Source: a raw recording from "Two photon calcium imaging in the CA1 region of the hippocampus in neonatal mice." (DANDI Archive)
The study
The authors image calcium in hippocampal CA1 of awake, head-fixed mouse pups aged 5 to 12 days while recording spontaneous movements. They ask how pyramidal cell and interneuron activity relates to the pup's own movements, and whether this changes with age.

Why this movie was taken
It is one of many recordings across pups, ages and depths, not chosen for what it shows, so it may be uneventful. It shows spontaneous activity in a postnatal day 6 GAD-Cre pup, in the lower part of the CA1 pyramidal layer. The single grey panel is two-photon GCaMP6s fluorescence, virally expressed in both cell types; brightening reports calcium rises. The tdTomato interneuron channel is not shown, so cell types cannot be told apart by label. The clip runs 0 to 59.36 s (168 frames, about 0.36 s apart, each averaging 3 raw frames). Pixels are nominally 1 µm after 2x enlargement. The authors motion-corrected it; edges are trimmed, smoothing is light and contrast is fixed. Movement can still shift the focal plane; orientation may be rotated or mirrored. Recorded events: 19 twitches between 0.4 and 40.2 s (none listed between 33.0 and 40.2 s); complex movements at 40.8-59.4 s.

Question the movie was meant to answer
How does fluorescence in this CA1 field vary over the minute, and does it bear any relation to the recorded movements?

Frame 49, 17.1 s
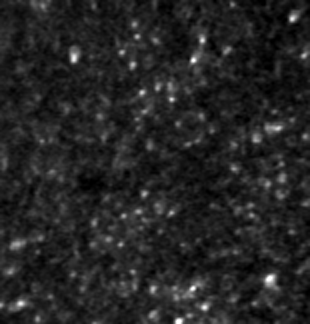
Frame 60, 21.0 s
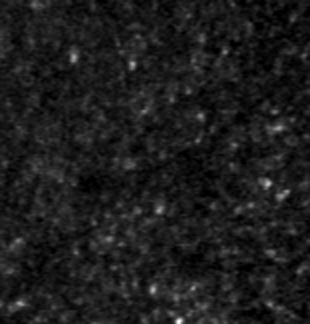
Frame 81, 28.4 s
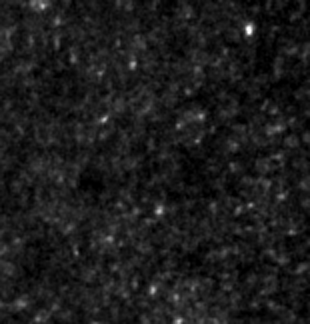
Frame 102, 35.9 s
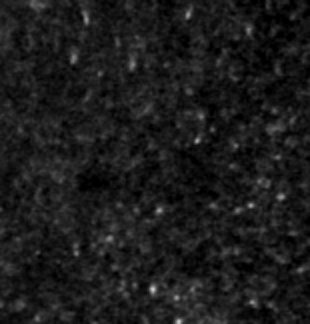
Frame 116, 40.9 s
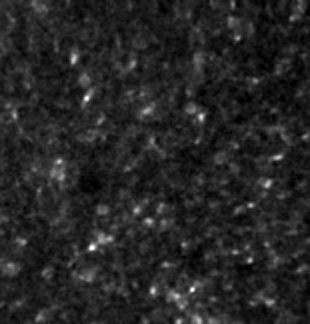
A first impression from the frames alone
Probably the same neighbouring pair joins both large events, and one cell shows the same lopsided calcium pattern each time. Frames: two profiles at nearly matching positions are bright at 18.5 s and again at 42.3 s. In the lower one a compact bright cap sits on the upper-right side of a dimmer round body on both occasions. It later shows as a ring, at 43.0-47.3 s. The upper one is also a broken ring at 38.7 s, before the second event. The notes treated these as separate late cells. Inference: this may be a repeatedly co-recruited local pair, with a stable compartment (dendrite base, thick cytoplasm, or an overlapping process) carrying more signal. The upper member was late in event 1 but already active before event 2, so recruitment order is not fixed.

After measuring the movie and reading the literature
A recurring lopsided spot, partly blurred by movement
In a six-day-old mouse pup's hippocampus, a small lopsided bright spot lit up in the same place in both large activity bursts, but it overlaps at least one other light source, and in the second burst its changing shape went along with an apparent loss of focus during movement.

This P6 CA1 field brightens as a population twice: during a run of twitches (about frame 53) and just after complex movements begin (about frame 121). The reader proposed that two neighbours join both events and that one cell shows the same lopsided pattern each time.

The pair claim must be narrowed. Both positions are bright in 2 of 2 events, but the upper was already active before event 2, and a strict jump test passes the pair in 1 of 2. The cap has no twice-recruited neighbour within 25 px by that test, so the excess of such neighbours in the field (13 against 5.3 expected) does not concern it. Their correlation is matched by 29% of neighbouring pairs. Order differs between the events, but two events cannot establish variability.

The lopsided pattern does recur: the cap-centred footprint matches between events at r 0.89, best of 25 sites and above the 99th percentile for mismatched sites. That supports the reader's image, not its cause. The "body" contains a persistent spot that jumped twice, once without the cap. The lower-right rim of the later ring was near-absent in event 1 and almost as bright as the cap at frames 118-119. More than one source is therefore likely.

Focus is a serious confound. Contrast fell below 0.6 in 41 of 60 persistent spots at frames 124-128, against 4 of 60 in event 1. The cap/rim ratio follows this index (rho 0.83; 0.48-0.94 in six other windows), and the cap re-brightens at frames 130 and 134 as the index recovers. Against this account, only 1 of 8 rim sectors follows focus step by step, the lower-left quadrant barely changes, frames 118 and 120 share an index but differ in shape, and frame 123 resembles event 1 while the index is low. It is one episode of about 20 dependent frames. Depth displacement is inferred, and averaging three raw frames could blend depths. Two overlapping cells, or one cell cut at two depths, remain open; a gradient inside one cell is possible but untested.

A contrast drop below 0.6 occurred in the main movie and in 1 of 3 others; the pair could not be looked for elsewhere. The source passages read do not describe it. Overlap of pup CA1 somata is the nearest known result (PMC7438055); z-drift is excluded or treated as missing in related neonatal work. Nothing general is left as new. Full-session raw frames with the red channel would be the needed test.

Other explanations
1) One cell with cap, dim flank and ring, cut at two depths: not excluded, about 30%. For: best footprint match of 25 sites (r 0.89), cap-body r 0.94 and 0.86 inside the two events. Against: rim leads the cap at frame 118 and mostly does not follow focus. A real calcium gradient within that cell: about 7%; the recurrence fits it, but an overlapping process or thick cytoplasm does so equally and no test here separates them.
2) A ring-shaped cell active in event 2 plus a separate cell or process making the cap in both: about 45%. For: rim-first at frame 118, rim not following focus. Against: no depth or cell-type data.
3) Co-recruited pair or micro-assembly: about 7%. Against: strict test 1 of 2 events; the cap has no twice-recruited neighbour within 25 px, so this pair is not among the 13 neighbouring doubles; 29% of neighbouring pairs have as high a correlation. For: the field as a whole has an excess of such doubles (13 against 5.3, p 0.006; 8 against 3.5, p 0.023 without the bottom cluster), which overlap, brightness gradients or depth motion could also give.
4) Noise, lateral drift or repeated frames: rejected.

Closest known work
Nearest: PMC7438055 (opened by passages), the same laboratory's tool: dense pup CA1 somata overlap and give false transients. Same problem; does not show this profile. PMC9762703 (opened by passages): neonatal CA1, ring-like templates against overlap, weak distance dependence of correlation, recurring motifs at P4, recordings with excessive z-drift excluded. PMC7318612 (opened by passages): axial shifts of several microns alter apparent signals in behaving adult mice, mainly small boutons; somata less. PMC11489827 (opened by passages): neonatal CA1, residual z-drift treated as missing data. PMC9363116 (source, opened by passages): synchrony and movement coupling. PMC8815790 (abstract only): unmixing neighbours. Left as new: nothing beyond this one example.

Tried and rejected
Processing: the clip averages 3 raw frames (0.36 s), smooths by 0.5 px, enlarges 2x, clips peaks and covers 504 of 12,500 raw frames. It cannot create a site brightening twice, but averaging across axial motion could blend two depths into cap plus ring, and order finer than 0.36 s is lost. Two-event sampling comes from the excerpt. Raw frames were not available. Duplicate frames: none. Three-part NMF mixed in the neighbour; four-part is descriptive. Splitting frames at index 0.65 gave no clean switch: the in-plane mean still shows ring plus cap (r 0.88; off-plane 0.66). Frame 123 resembles event 1 (r 0.81) despite low index (0.44), against the focus account. My first version counted the pair as joining both events and implied it belonged to the neighbour excess; a check does not support that under the strict test.

